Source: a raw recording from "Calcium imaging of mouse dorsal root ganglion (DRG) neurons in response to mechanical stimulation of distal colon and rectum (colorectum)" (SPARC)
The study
The authors image dorsal root ganglia (DRG, T12 to S1) still connected to the colorectum ex vivo in 32–34°C Krebs solution, to characterise how colorectal afferents respond to osmotic and inflammatory stimuli and where they lie. Mechanical stimuli (distension, mucosal shear) come first, then chemicals.

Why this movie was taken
It is one of many recordings made to find ganglion neurons responding to each stimulus. It shows the S1 ganglion of mouse 20201009 (saline group; sex and age not given). VGLUT2 sensory neurons express GCaMP6f, brighter when calcium rises; only a small share of a ganglion's neurons serve the colon. Widefield. The stimulus, read from the file name, is graded distension (15 to 60 mmHg); onset times are not recorded. "Lyr1" is probably a focal layer. Left: fluorescence. Right: same field, aligned, each spot's rise over baseline relative to its surroundings (black none, white 9%), smoothed; it hides field-wide changes, and movement, focus shifts or debris can light it up. 175 frames, one in 7 of 1225, so brief events can be missed; no time stamps (complete recordings of this series last about 30–35 s) and no reliable scale.

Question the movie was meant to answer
Do any S1 neurons change their calcium during colorectal distension, and if so which, when and how strongly?

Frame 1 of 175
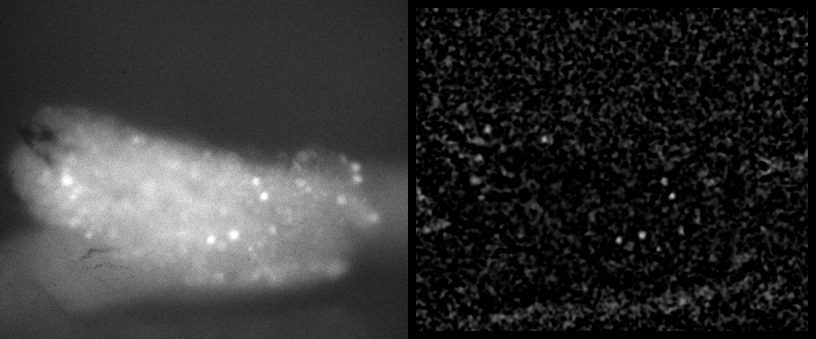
The S1 dorsal root ganglion holds the cell bodies of sensory neurons, each with one axon that splits toward the periphery and the spinal cord. A few of them send their peripheral branch to the distal colon and rectum. When distension stretches the gut wall, mechanically gated channels in those endings depolarise them, and spikes travel along the nerve. Spikes that invade the soma open voltage-gated calcium channels, so GCaMP6f should brighten in that neuron alone, usually rising fast and decaying over a second or so. Graded pressure can therefore separate low- from high-threshold afferents.

At this moment the ganglion looks largely at rest: most somata merge into a diffuse glow, partly out-of-focus light from deeper cells, while a scattered minority stand out. Those neurons may express more GCaMP6f, lie nearer the focal plane, or hold high resting calcium, possibly from dissection injury; one frame cannot tell which.

Several of these somata, including two neighbouring pairs in the mid-ganglion, already sit slightly above baseline in the change map. They may be spontaneously active, but bleaching or a small focus shift after the start would also favour the brightest cells. With stimulus onset unknown, I would not yet call them distension responses.

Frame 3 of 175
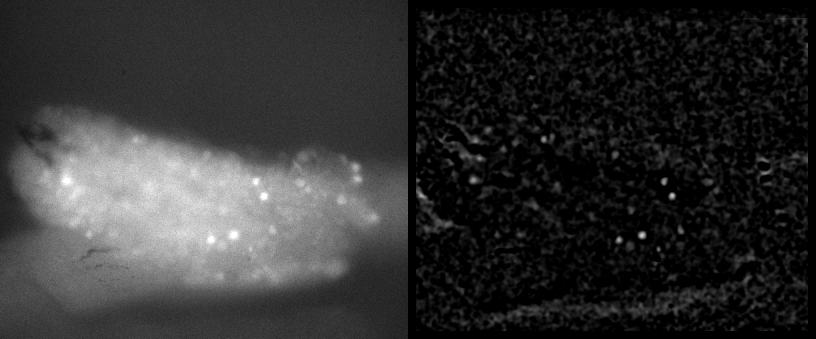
No sensory neuron has fired a clear calcium transient yet, and the ganglion still looks at rest. The two mid-ganglion pairs hold the same modest elevation, with no new rise and no obvious decline. If this recording lasts about as long as others in the series, roughly 0.4 s has passed. A single-spike GCaMP6f transient would probably have begun to fade by then, so an isolated spike in each cell is less likely, though temporal smoothing of the map could mask a decline. Steady low-rate firing remains possible, but four of the brightest somata being raised together from the start fits bleaching or a slight focus offset better.

One small spot near the torn-looking end of the ganglion weakens, while thin outlines show along the tissue folds beside it and at the opposite end. The ganglion itself has not moved measurably, so these outlines more likely mark a standing focus difference from baseline, and I would not read the fading spot as a neuron's calcium falling. Nothing here can be tied to distension.

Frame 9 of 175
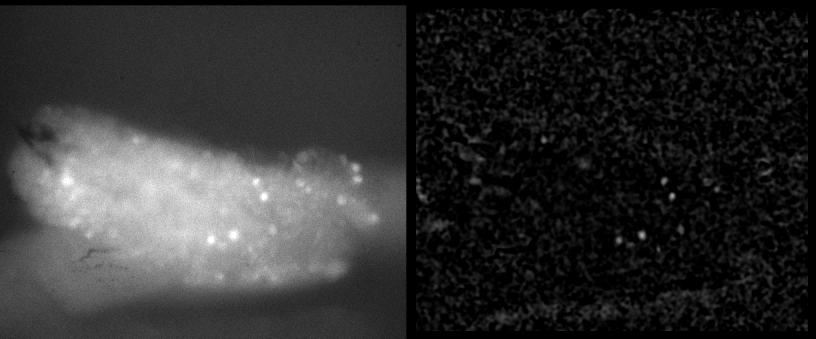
The ganglion starts to move at about frame 8, probably because the first distension step pulls on its attached nerve, and no sensory neuron shows a clear calcium transient yet. A second recording of this ganglion shifts at the same moment, as computer-controlled pressure steps would produce; such valves drive distension in the published version of this preparation [PMC6513768]. Bath flow or drift is less likely to be so punctual.

The two mid-ganglion pairs stay level for about a second, if the recording has the usual length, and then dim modestly in the change map as the tissue shifts and softens slightly. The soma and tissue folds near the torn end weaken alongside them. Neurons ending separate bursts would not be expected to fade in step with connective tissue, so a focus change fits better than falling calcium.

A faint, diffuse patch appears in the upper mid-ganglion with the shift. It could be a deeper soma starting to respond to stretch, but arriving with movement it needs to persist or grow before it counts.

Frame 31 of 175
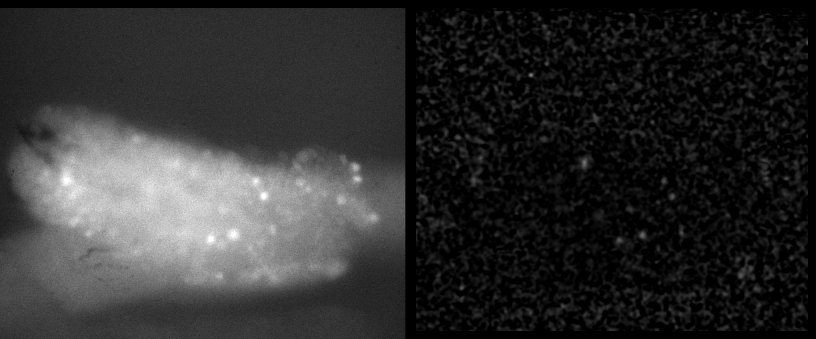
Two neurons become candidates for a real calcium rise while the ganglion stays displaced, probably held by the first pressure step. At the narrow end, a compact, soma-sized spot beside the outermost soma appears roughly 0.6 s after the shift began, climbs within about 0.6 s, holds for nearly 2 s and fades around frames 21 to 25, if the recording has the usual length. It stays fixed to the tissue, its raw fluorescence rises about 7%, and it goes while the ganglion is still held, so neither focus nor drifting debris explains it well. A burst that adapts during maintained stretch would look like this. The sharp dot outside the ganglion differs: it stays lit for as long as the tissue is displaced, as a fixed speck on the optics would.

In the upper mid-ganglion, the soft patch peaks near frame 11, sinks, flickers near frame 22 and returns strongest near frame 30, about 4% in raw fluorescence. The bright pairs stay low and position is steady, so intermittent firing in a deeper neuron fits. The diffuse patch at the lower corner of the narrow end came with the shift and lasts, so movement is likelier there.

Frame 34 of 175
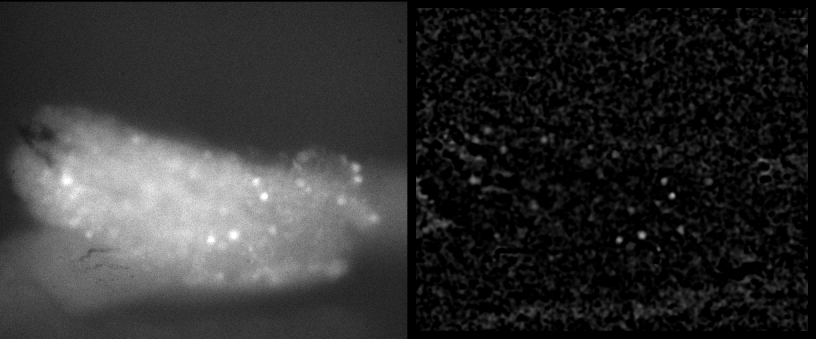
The first pressure step probably ends here: the ganglion returns most of the way toward its starting position and focus in a single move of about 0.2 s, if the recording has the usual length. It had been displaced for about 25 frames, roughly 5 s, which matches the 5 s distension steps published for this preparation [PMC6513768].

Both mid-ganglion pairs and several dimmer somata brighten together with that move, and crescent outlines around narrow-end somata and torn-end folds strengthen too. Synchronous firing would not outline cell edges and connective tissue. The pairs' recovery also shows that bleaching alone cannot explain their earlier fading; focus or movement fits better.

The upper mid-ganglion candidate weakens from about frame 30, just before the move, and keeps falling through it. Calcium clearing after a burst would do this, although a deeper soma would also lose contrast as shallower ones sharpen. No neuron brightens as a clear response to the release.

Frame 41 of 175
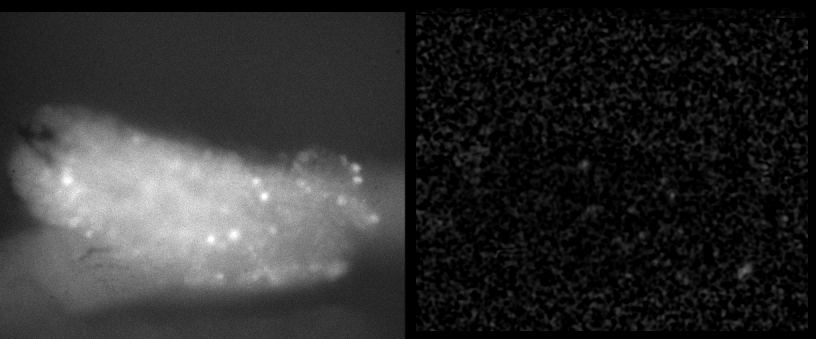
One neuron in the upper mid-ganglion probably fires a brief burst while the gut is unloaded between steps. A soft-edged spot at the same site brightens within about 0.4 s if the recording has the usual length, peaks near frames 37 to 38 at about 3%, then dims by about a third over the following half second. Fast calcium entry during spikes followed by slower clearance would give that shape in GCaMP6f, and its local raw fluorescence rises with it. The rise comes while both mid-ganglion pairs and the fold outlines hold steady, so a focus change explains it poorly. Firing during the rest period weakens the idea that held pressure drives this cell; spontaneous activity or a discharge after release would both fit.

The ganglion then moves again across frames 40 and 41, about one and a half times as far as before, probably with the second pressure step. Both pairs nearly vanish from the change map together with the fold outlines. The diffuse patch at the lower corner of the narrow end returns with that shift, so movement remains its likelier cause.

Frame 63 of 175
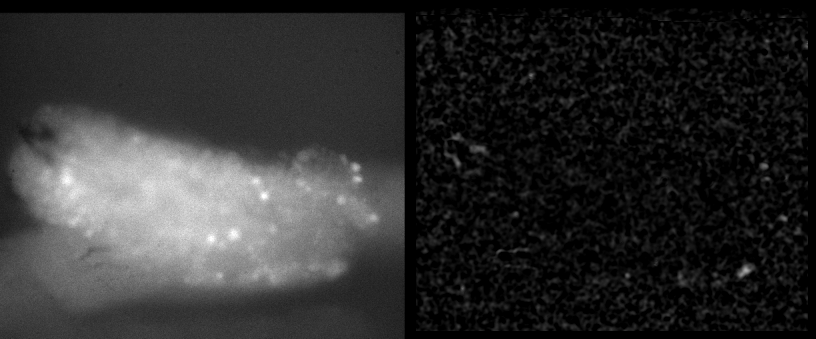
The upper mid-ganglion neuron probably fires in several short bursts and then falls silent, while the ganglion stays where the second pressure step has probably put it. Its spot peaks again near frame 42, sinks into the noise, and returns near frames 51 and 56, about 1 to 2 s apart if the recording has the usual length, before disappearing by frame 60. Position hardly changes meanwhile, so movement explains these rises poorly. It stops while the tissue is still held, and it was also active before this step began, so it looks like an intermittently firing neuron rather than an afferent that encodes pressure. A local focus change remains possible at this signal level.

The torn-end folds, narrow-end soma edges and a small lower-margin soma light up early and mostly persist. The patch at the lower corner of the narrow end is more than twice as strong as in the smaller first displacement and then varies only modestly. It overlies bright somata, so a sustained calcium rise is possible, but its growth with displacement alongside connective tissue favours refocusing.

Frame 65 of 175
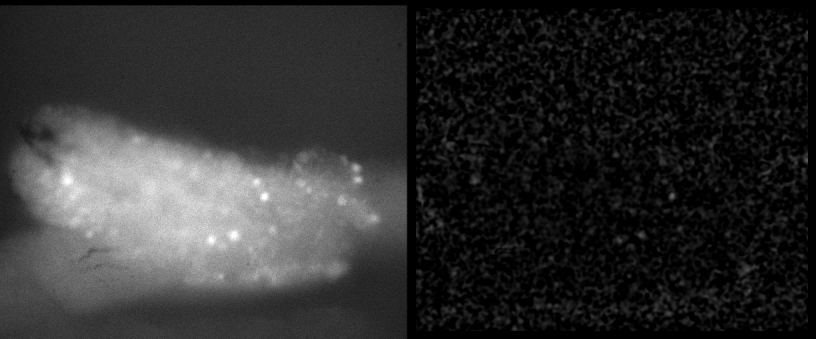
The second pressure step probably ends: the ganglion slips back toward its starting position and focus, and no neuron shows a new calcium transient. Little changes at first; then, in one step within about 0.2 s if the recording has the usual length, the torn-end folds, narrow-end somata and small lower-margin soma all lose most of their signal. Both neurons of the lower mid-ganglion pair and one of the upper pair reappear faintly at that step, the reverse of their earlier disappearance, so they need not be firing. The displacement lasted close to 5 s, like the first, as expected of timed distension steps.

The patch at the lower corner of the narrow end collapses too. Calcium clearance from a soma should follow its own decay rather than drop together with connective tissue, which further weakens a sustained response there. A faint remnant fits a return that is not quite complete. The upper mid-ganglion candidate stays silent through the release.

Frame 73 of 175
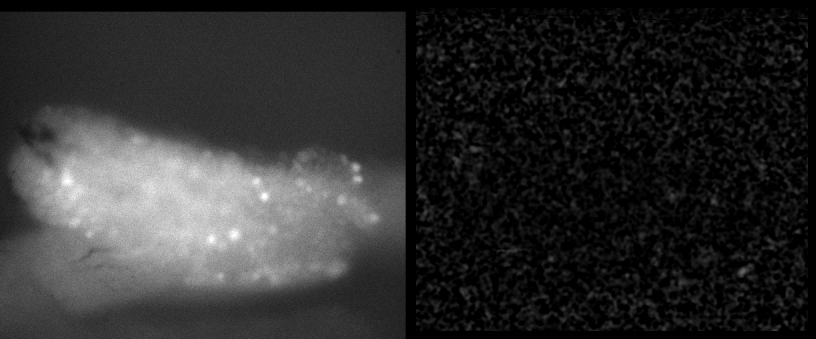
The ganglion returns to near its starting position and focus, rests about 1.5 s if the recording has the usual length, and then shifts away again at frame 73, probably with the third pressure step. Both mid-ganglion pairs and several dimmer somata brighten, hold and then all but vanish as the alignment jumps. Crescents around a narrow-end soma and the torn-end folds come and go with them. Independent neurons would not stop together with connective tissue, and calcium clearance would leave a decaying tail.

The patch at the lower corner of the narrow end does the opposite, staying faint while the pairs are lit and sharpening as they disappear. That again ties it to the displaced position.

A deeper site beyond the upper pair, toward the narrow end, begins to brighten by 1 to 2% from about frame 68, while the tissue is still at rest. If that is calcium, this step did not start it. A soft spot between the two pairs also strengthens faintly, too near the noise to call a transient.

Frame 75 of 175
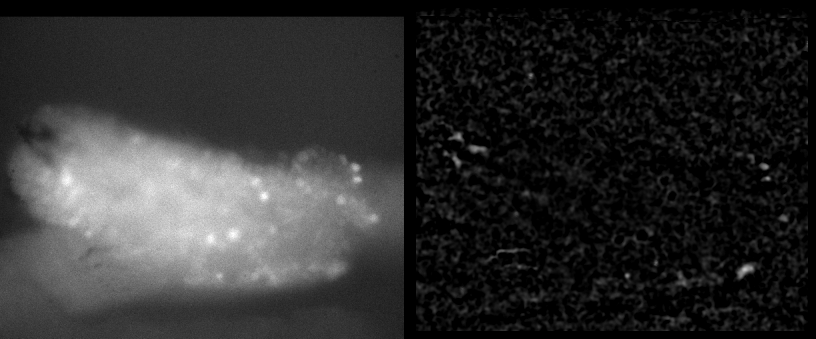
The ganglion completes its third displacement, moving further than in the second, which suits a higher distending pressure; I see no convincing neuronal response. In one step of about 0.2 s, if the recording has the usual length, the torn-end folds, several narrow-end somata, the small lower-margin soma and the lower-corner patch all strengthen as the alignment jumps; they then hold with little change. Neurons driven by stretch could fire together, but connective tissue cannot join them.

The mid-ganglion pairs add evidence for defocus: each soma is now a dark centre inside a faint ring, and the cells look softer in the raw image. Blur spreads a soma's light into its surroundings, whereas falling calcium would dim it without adding a halo. The narrow end sharpens meanwhile, so the ganglion is probably tilting as its nerve is pulled.

The lower-corner patch again follows this position, which further weakens a calcium response there. The upper mid-ganglion candidate shows no clear burst, but it lies in the region that is blurring, so weak firing could be missed.

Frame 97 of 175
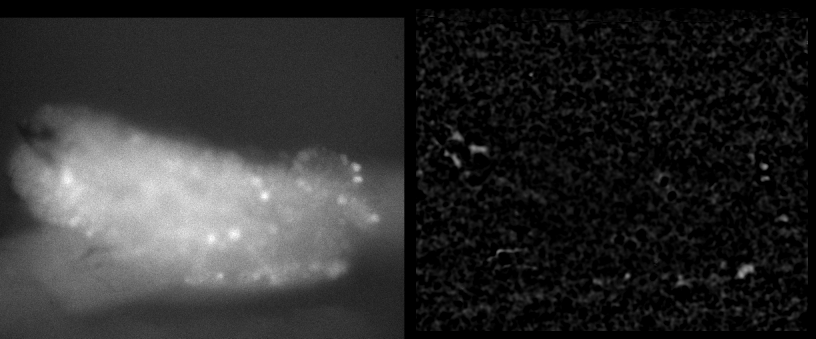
One neuron between the upper mid-ganglion pair and the narrow end probably fires a burst about 2.5 s into the third displacement, if the recording has the usual length. Its soft-edged spot starts slightly raised, climbs over about 0.7 s to a peak of about 4% near frames 85 to 86, has mostly faded 0.7 s later, flickers again and sinks toward its starting level. The pairs' halos, torn-end folds and narrow-end somata stay nearly steady around that peak, so whole-ganglion movement explains it poorly. Local raw fluorescence rises with it. Spikes loading the soma with calcium, followed by clearance, fit better. It lies many soma diameters from the upper mid-ganglion candidate, so this is a different cell.

The ganglion otherwise stays displaced, and the lower-corner patch changes too little to read as calcium clearance. High-threshold colorectal afferents respond to noxious pressures in this preparation [PMC6513768], so such a response is possible. However, this site was already slightly raised before the step, and one late burst is weak evidence for it.

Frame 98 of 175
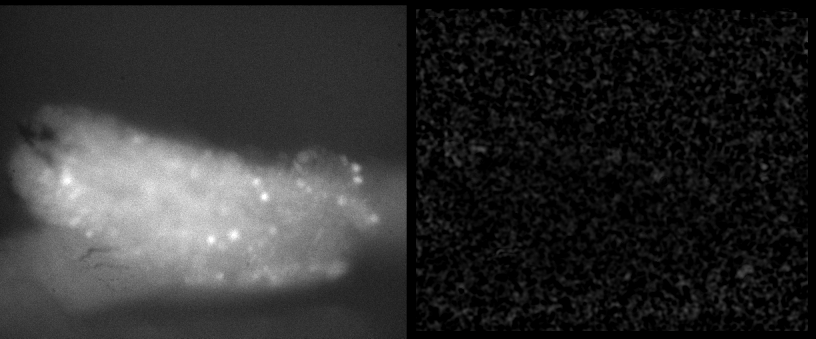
The third pressure step probably ends: the ganglion snaps back toward its starting position and focus after about 5 s displaced, and no neuron shows a new calcium transient. Within one step of about 0.2 s, if the recording has the usual length, the torn-end folds, narrow-end somata, small lower-margin soma and lower-corner patch all sink almost into the noise. The mid-ganglion pairs lose their dark centres and halos, and individual somata look crisper in the raw image, as refocusing predicts. The patch and the folds leave similarly faint remnants, so the patch's residue is more likely incomplete return than lingering calcium.

Returns near frames 33, 65 and 98 are about 6.5 s apart, made of roughly 5 s displaced and 1.5 s at rest. Each displacement has been larger than the one before. A graded series of 5 s distensions, each released, predicts both features; pulsing bath flow or rhythmic contraction would have no reason to grow in regular steps.

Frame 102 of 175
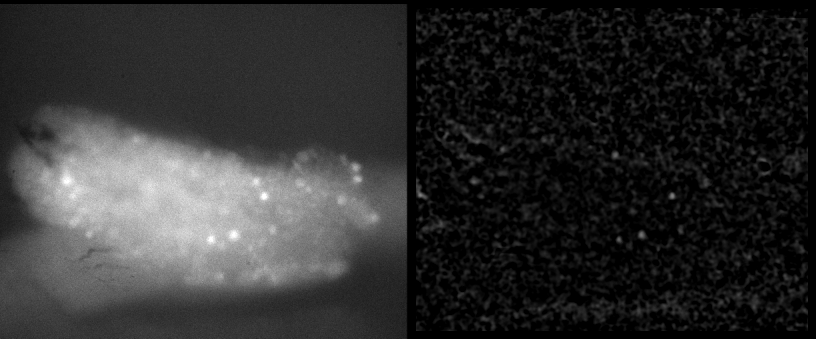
The ganglion rests near its starting position between pressure steps, and no neuron shows a convincing calcium response to the release. Most of the return came in the previous move; over roughly 0.8 s here, if the recording has the usual length, the tissue creeps back only slightly further. Both lower mid-ganglion somata and one of the upper pair reappear, strengthen for one more step, then hold, partly because the map's temporal smoothing lags the tissue. The lower-corner patch's remnant vanishes, supporting incomplete return over lingering calcium.

A soma at the narrow end meanwhile becomes a dark centre inside a partial ring, as the mid-ganglion pairs did when displaced. The two regions trade focus, which strengthens the case for tilting, though local misalignment could add to it.

One compact spot near the upper margin emerges with the pairs and plateaus, overlying a dim soma. A small calcium rise there is possible, but its shared timing favours refocusing.

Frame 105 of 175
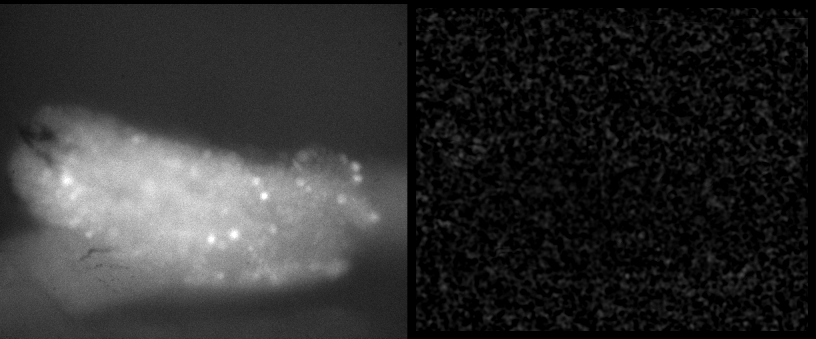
The ganglion stays at rest between pressure steps, and no neuron shows a convincing calcium response. The mid-ganglion somata appear to vanish from the change map in the last step, together with the ringed soma at the narrow end, the torn-end folds and the spot near the upper margin. In the raw fluorescence, however, the same somata are as bright and sharp as before, and the ganglion has not moved. Because the map is smoothed in time, that loss is most likely a trace of the next moment blended in, so it reports neither calcium falling nor a departure.

A neuron could not fake this pattern, since calcium would clear cell by cell and leave connective tissue unaffected. The rest period has now lasted about 1.6 s, if the recording has the usual length, like the pauses before it.

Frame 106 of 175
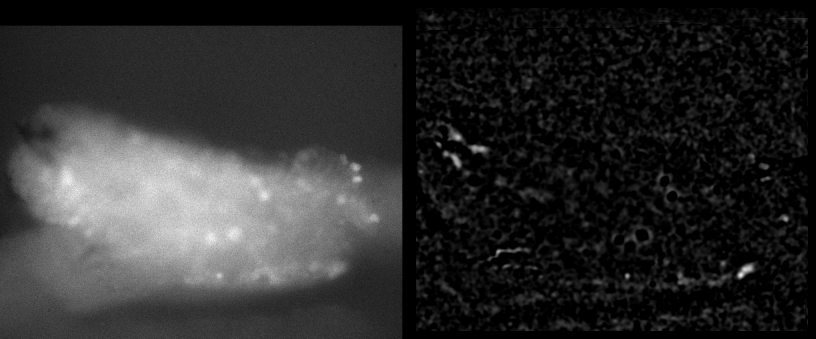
The fourth and largest pressure step probably arrives: the ganglion jumps into its displaced, defocused position within about 0.2 s, if the recording has the usual length, and no neuron shows a convincing calcium response. This move is about three times as large as the first, in line with rising distension pressure. The torn-end folds, several narrow-end somata, the small lower-margin soma and the lower-corner patch light up together, while the mid-ganglion pairs become dark centres inside faint rings.

A thin crease in the tissue below the ganglion is especially telling. It is sharply dark in the raw image beforehand and then blurs away, so its bright line in the change map is probably surrounding light spreading into a gap, with no neuron needed. Somata along the lower margin and lower corner sharpen as the mid-ganglion cells soften, which supports tilting and suggests the corner patch is cells coming into focus. Stretch of the gut therefore reaches the ganglion as a pull on its nerve, whether or not any neuron fires.

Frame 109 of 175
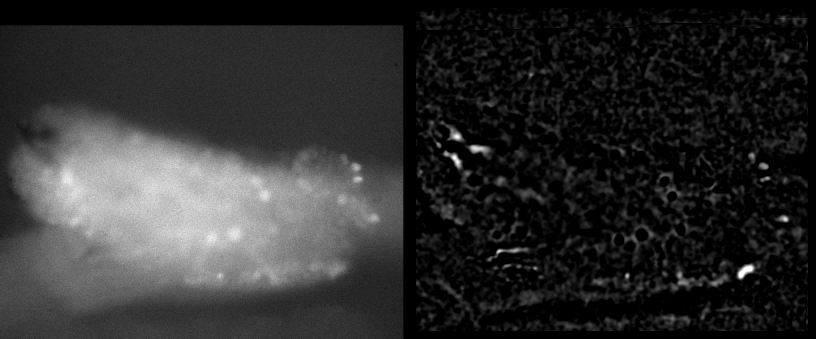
The ganglion holds the position that the fourth pressure step probably gave it, moving no further, and no neuron shows a convincing calcium response to distension. The lower-corner patch, lower-margin somata and torn-end folds strengthen together in the first step of about 0.2 s, if the recording has the usual length, while more mid-ganglion somata become dark centres; little changes over the next two steps. Because displacement and sharpness are already steady, that lag is mostly the map's smoothing.

The lower-corner patch fills out and comes close to the top of the map's range. Cells there could be adding real calcium, since a stretch-driven afferent might fire with each step, but a plateau that grows with displacement alongside connective tissue fits refocusing better. At that ceiling, any small transient on top would be hidden. The upper mid-ganglion candidate shows no distinct burst, although it now lies in a blurred region where a weak one could be missed.

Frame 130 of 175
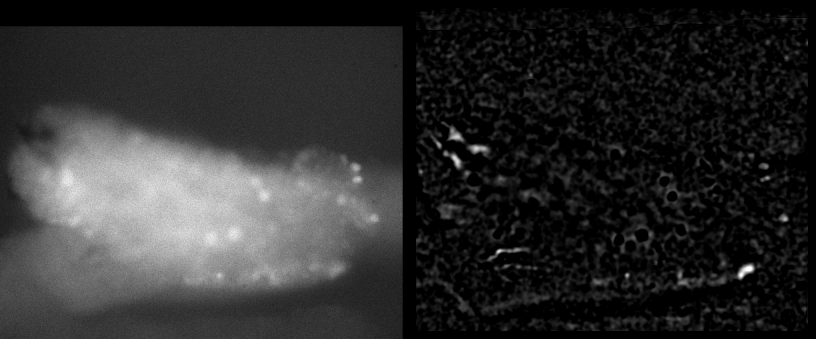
The ganglion holds its displaced, tilted position for about 4 s more, if the recording has the usual length, probably under the highest pressure, and one neuron shows a weak rise. The site between the upper pair and the narrow end that brightened during the third displacement climbs to about 2.5% near frames 115 to 117, then sinks back over the next 2 s. The surrounding halos and folds stay steady, so brief firing is possible. It again comes about 2 s after the step begins, but the signal is small and sits among blurred cell edges.

The torn-end folds, mid-ganglion halos and lower-corner patch stay nearly steady until the last step, when they dim in the map although the tissue has not yet moved or refocused. That dimming is the map's smoothing and does not report calcium.

One narrow-end soma fades early while its two neighbours largely hold; calcium could be clearing there, but local drift is at least as likely. The lower-corner patch remains near the map's ceiling, so small transients there could be missed.

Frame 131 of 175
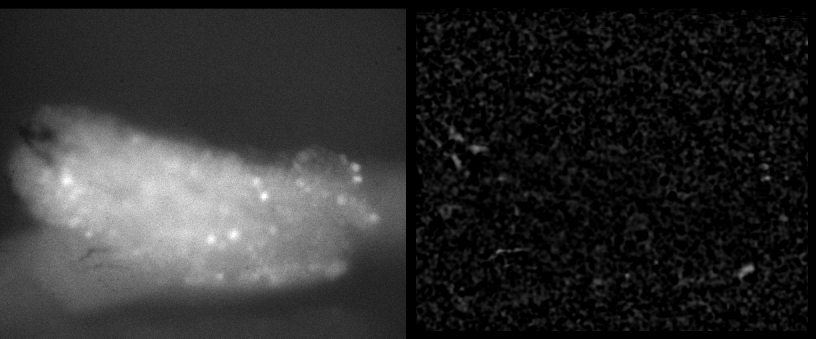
The fourth pressure step probably ends: the ganglion snaps most of the way back toward its starting position and focus, and no neuron shows a new calcium transient. Within one step of about 0.2 s, if the recording has the usual length, the torn-end folds, narrow-end somata and lower-corner patch all drop to faint remnants and the mid-ganglion pairs lose most of their halos. In the raw image those pairs sharpen and the crease below the ganglion is dark again, which refocusing explains and calcium does not.

The lower-corner patch falls from near the map's ceiling together with folds and crease, so any sustained calcium rise there must have been small.

This hold also lasted about 5 s. Four displacements of equal length and increasing size match the published protocol of 5 s steps at 15, 30, 45 and 60 mmHg [PMC6513768]. Pulsing bath flow or gut contraction would not be expected to reproduce both the timing and the grading.

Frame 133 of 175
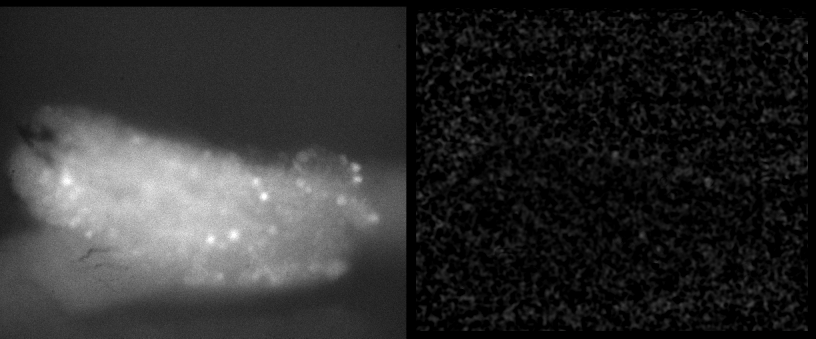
The ganglion continues to relax toward its starting position and focus, and no neuron shows a clear calcium transient. Over roughly 0.4 s, if the recording has the usual length, the lower-corner patch, torn-end folds and crease fade into the noise in the map and the narrow-end pair fades too. Since the patch leaves no tail beyond the connective tissue, its remnant in the last note was probably incomplete return.

The mid-ganglion pairs differ from earlier returns: only one lower-pair soma reappears, barely above noise. The ganglion is still more displaced than in earlier rest periods and its somata are slightly softer, so the tissue is probably recovering slowly from the largest pull. That explains the weak pairs better than bleaching or lower resting calcium.

A faint, soft spot between the upper pair and the narrow end appears at the first step and holds. It coincides with a soma visible throughout the raw image, a few soma diameters from the neuron that probably fired during the last two displacements. That neuron is silent now, so the spot is refocusing and not a new burst.

